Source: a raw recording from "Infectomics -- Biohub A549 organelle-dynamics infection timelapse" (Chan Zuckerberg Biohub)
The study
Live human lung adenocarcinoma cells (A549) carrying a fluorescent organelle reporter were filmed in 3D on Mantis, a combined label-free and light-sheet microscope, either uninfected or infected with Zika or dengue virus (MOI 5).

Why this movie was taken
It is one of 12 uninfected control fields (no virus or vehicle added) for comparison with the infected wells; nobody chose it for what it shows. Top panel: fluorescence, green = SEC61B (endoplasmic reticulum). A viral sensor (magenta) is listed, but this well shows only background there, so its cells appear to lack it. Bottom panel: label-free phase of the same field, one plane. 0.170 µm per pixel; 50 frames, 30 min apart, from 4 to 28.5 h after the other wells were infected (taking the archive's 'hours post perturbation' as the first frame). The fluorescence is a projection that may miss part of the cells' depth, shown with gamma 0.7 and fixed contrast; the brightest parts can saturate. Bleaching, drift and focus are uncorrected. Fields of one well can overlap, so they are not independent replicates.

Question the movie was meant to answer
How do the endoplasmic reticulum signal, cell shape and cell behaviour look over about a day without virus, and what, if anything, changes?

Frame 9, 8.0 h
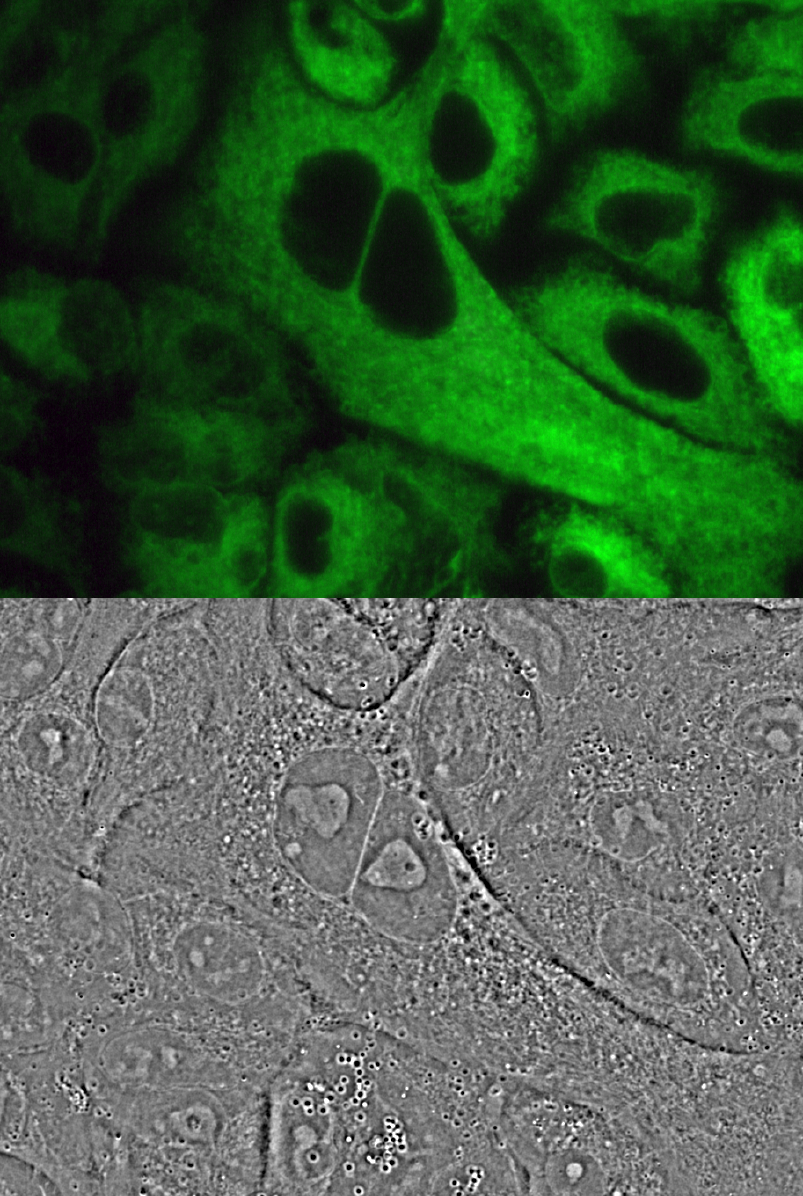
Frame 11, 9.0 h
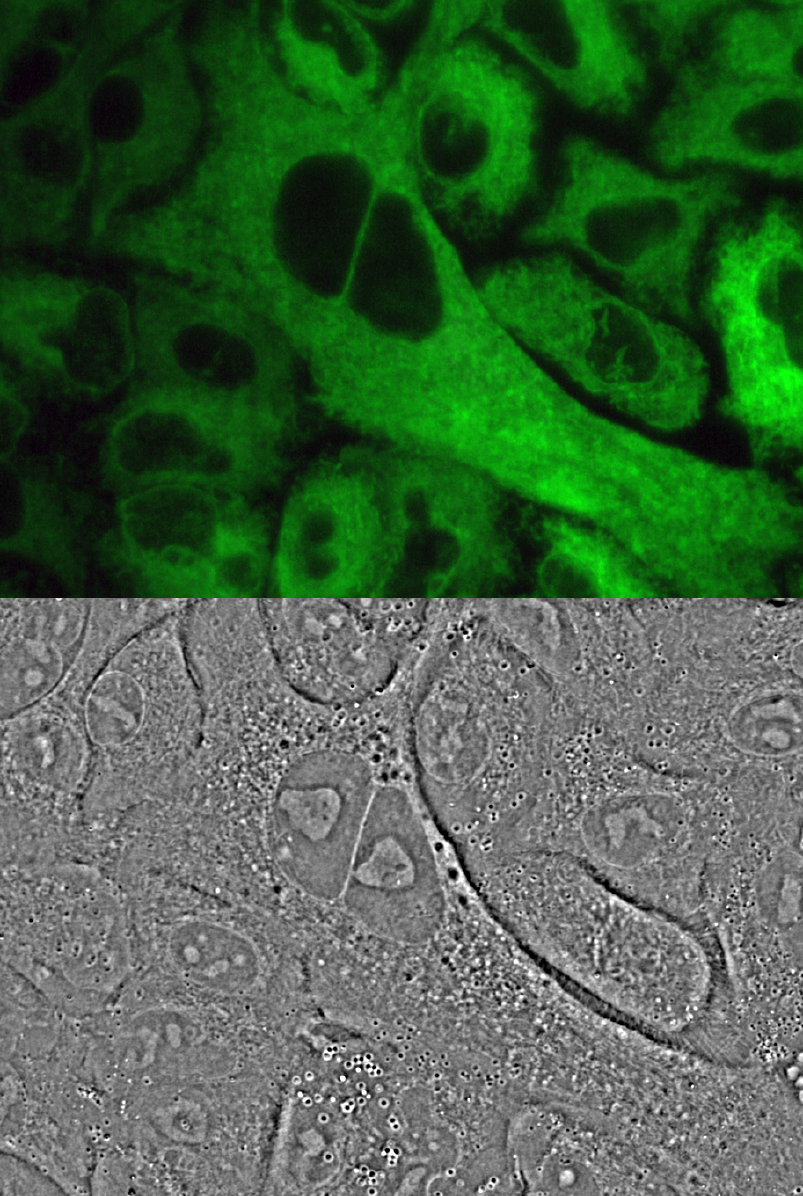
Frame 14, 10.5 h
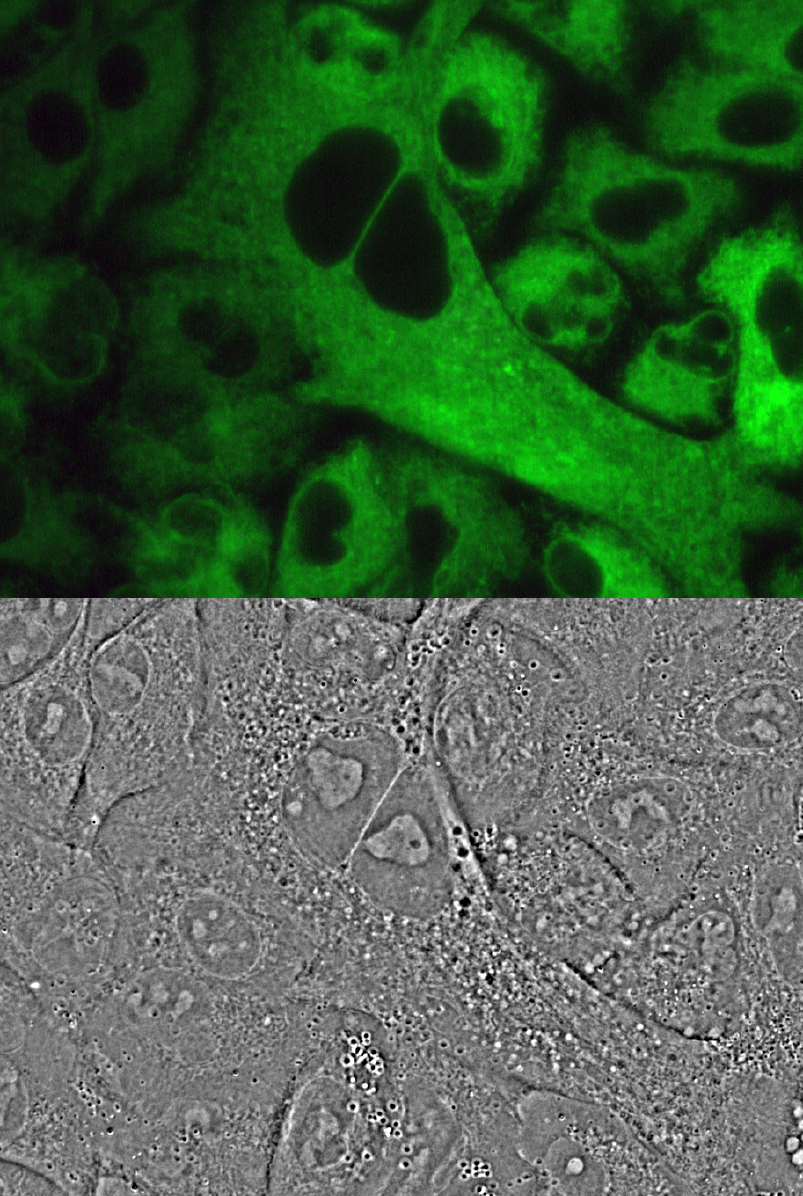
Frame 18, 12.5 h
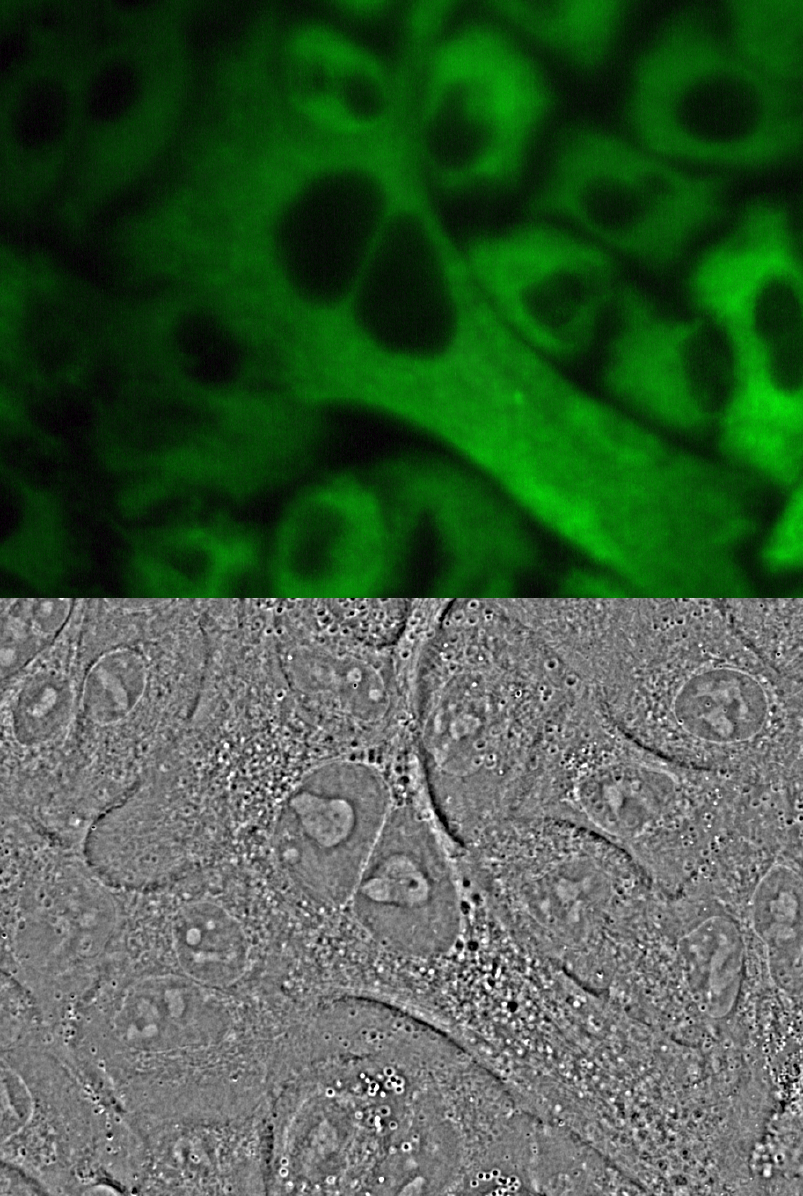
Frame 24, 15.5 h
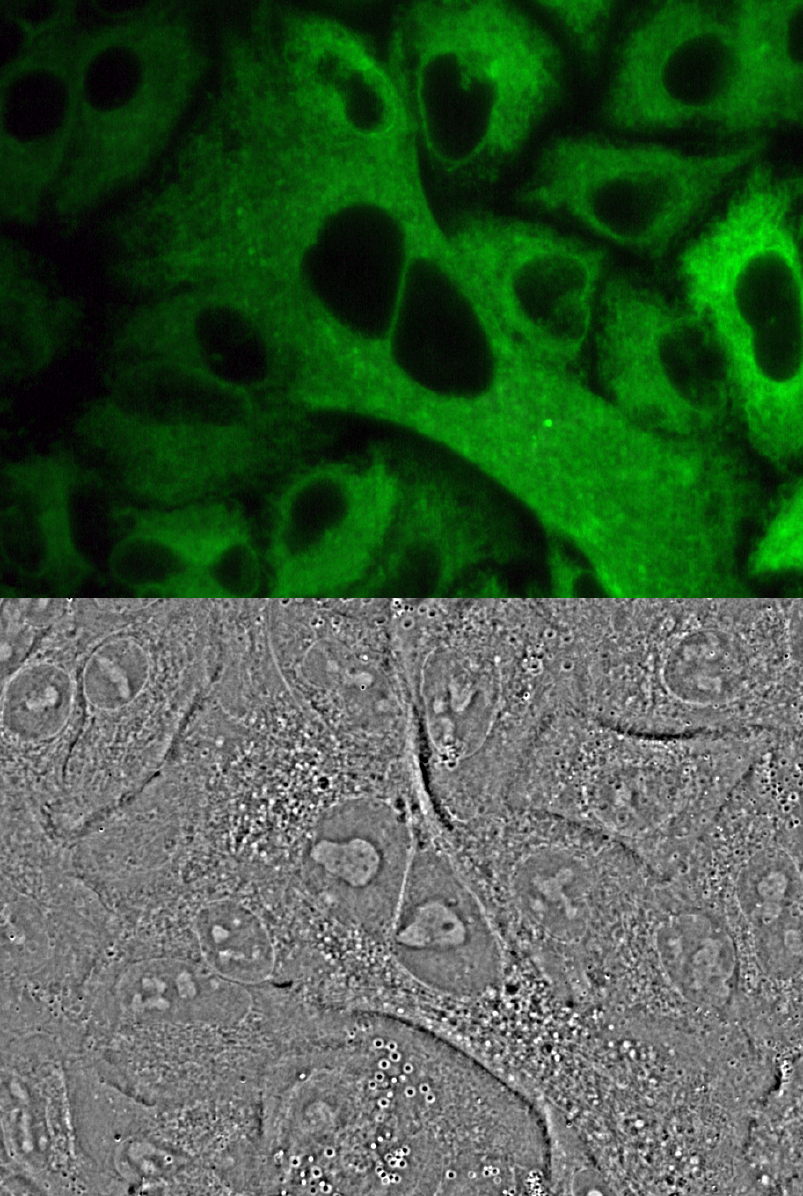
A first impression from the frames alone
Refractile granules build up massively in the one large non-dividing cell. Phase shows scattered granules at 4-8 h, then dense caps around the paired nuclei and filling the arm by about 18 h. Most neighbours show no comparable change. No virus is present, so this is a large unprovoked change in cytoplasmic content. Inference: lipid droplets, lysosomes, lamellar-body-like vesicles or autophagic bodies may accumulate in a cell that keeps growing without dividing. Simple crowding as the cell contracts is an alternative, because margins draw in over the same period.

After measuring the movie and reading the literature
Granules build up in a large two-nucleus cell
In an uninfected dish, one large lung cell with two nuclei that was not seen to divide grew much grainier over a day, and one of two other two-nucleus cells checked did so more weakly; what the grains are and why they appear were not tested directly.

Three tests that would settle this could not be run: a lysosome or lipid marker, the full 3D stack, and an unilluminated well. What follows is about one plane through one strong cell.

The large cell with two nuclei does become granular. Fine scattered grains give way to caps beside the nuclei and down the lower arm, then to packed perinuclear cytoplasm. Granule power around the nuclei rises from about 240 to 656, and granule-rich area in a fixed ring from about 305 to 1093 µm². No division is seen.

Two phases can be separated. From 8 to 18.5 h, the reported window, the visible outline enlarges while summed granule power rises about 1.7-fold, whichever border is used and at every distance from the nuclei. Packing by a shrinking outline does not explain this. After 18.5 h summed power is flat while the outline loses 31% of its area, so the densest late picture is largely what crowding, or cytoplasm leaving the frame, would give. Countable spots rise only 1.2-fold and grain width does not grow after 8 h, so the early change is mainly stronger contrast.

Imaging could have produced part of it. One plane samples more grains if the cell thickens; the first frame is more basal; nucleoplasm and the rest of the field also gain texture, about 1.5-fold. The ratio to nucleoplasm doubles over the movie but rises only about 1.1-fold in the reported window. Fluorescence focus does not drive the trend. The fluorescence projection matters only for the magenta comparison.

The cell is extreme rather than alone. Five of five followed neighbours rise 7-36%, against threefold. Of two other binucleate cells, one rises threefold from a lower start and one does not rise. Three of four other uninfected fields and one dengue field become more granular overall. Three cells cannot show that size or binucleation matters.

What the grains are is inferred. They look unlike the hard, dark-cored spheres that are probably lipid droplets. In both fields of the sensor-bearing well B4, granular regions come to match regions of magenta puncta (rho up to 0.59 and 0.38, displaced maps near 0), but pixel-level agreement is very weak. If those puncta are lysosomes, the grains are probably endo-lysosomal or autophagic; that was not shown.

The nearest paper opened, PMC5085087, reports vesicles and later multilamellar bodies in A549 over weeks as division slows. What is left as new is a one-day, single-cell course of unidentified grains. The archive record does not mention it. I rate it a real but modest example of a known kind.

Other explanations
(a) Constant content, sampled more by one plane as the cell thickens, or vesicles moving in depth or in from outside the frame: about 30%. For: only one plane; footprint shrinks 31% after frame 30 with flat summed power. Against: frames 9-30 rise with larger footprint. Not excluded.
(b) Neutral-lipid droplets: about 10%. Against: different look; hard-droplet area falls in both B4 fields (0.083 to 0.050, 0.080 to 0.028). No lipid stain.
(c) Change in phase plane or reconstruction contrast: about 15%. For: frame 1 is more basal (fibres visible); nucleoplasm and field power rise about 1.5-fold; the annulus/nucleoplasm ratio rises only 1.1-fold over frames 9-30. Against: sharp nuclei throughout, steady trend, and the ratio doubles over the whole movie.
Possible drivers (illumination, medium depletion, crowding, polyploidy or senescence) are untested.

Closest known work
Nearest opened: PMC5085087 (selected passages). A549 in long-term Ham's F12 culture show phase-visible uniform vesicles, Oil Red O lipid, autophagy genes up, and multilamellar bodies by day 21 as proliferation falls. Same: vesicles accumulate in A549 that divide less. Differs: weeks, whole populations, special medium, stained and sectioned. Left as new: only a one-day, single-cell time course in a binucleate cell, of unidentified grains.
PMC6199859 (opened, selected passages): staurosporine-induced large A549 cells that rarely divide; the passages retrieved do not describe granules.
PMC11496782 (opened, selected passages): label-free phase in Vero cells separates lysosomes (darker vesicles) from droplets (bright with dark edges); its contrast does not transfer directly here.
Abstracts only: PMC6922317, PMC12369006, PMC11166935 (label-free tracking of organelles in single cells); PMC3931630, PMC10085801, PMC13399571 (red fluorescent proteins in lysosomes).

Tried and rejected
Whole-cell spot counting: likely saturates in crowded texture. Bare-substrate noise boxes: cells moved in, so most values are unusable. ER brightness as thickness: falls 0.44 to 0.20, confounded by bleaching and focus. Annulus on the B4 binucleate cell: did not rise, droplets and frame edge interfere. Granule-to-punctum colocalisation: too weak. My earlier statement that grains become larger: rejected for frames 9-50 by the width measurement.

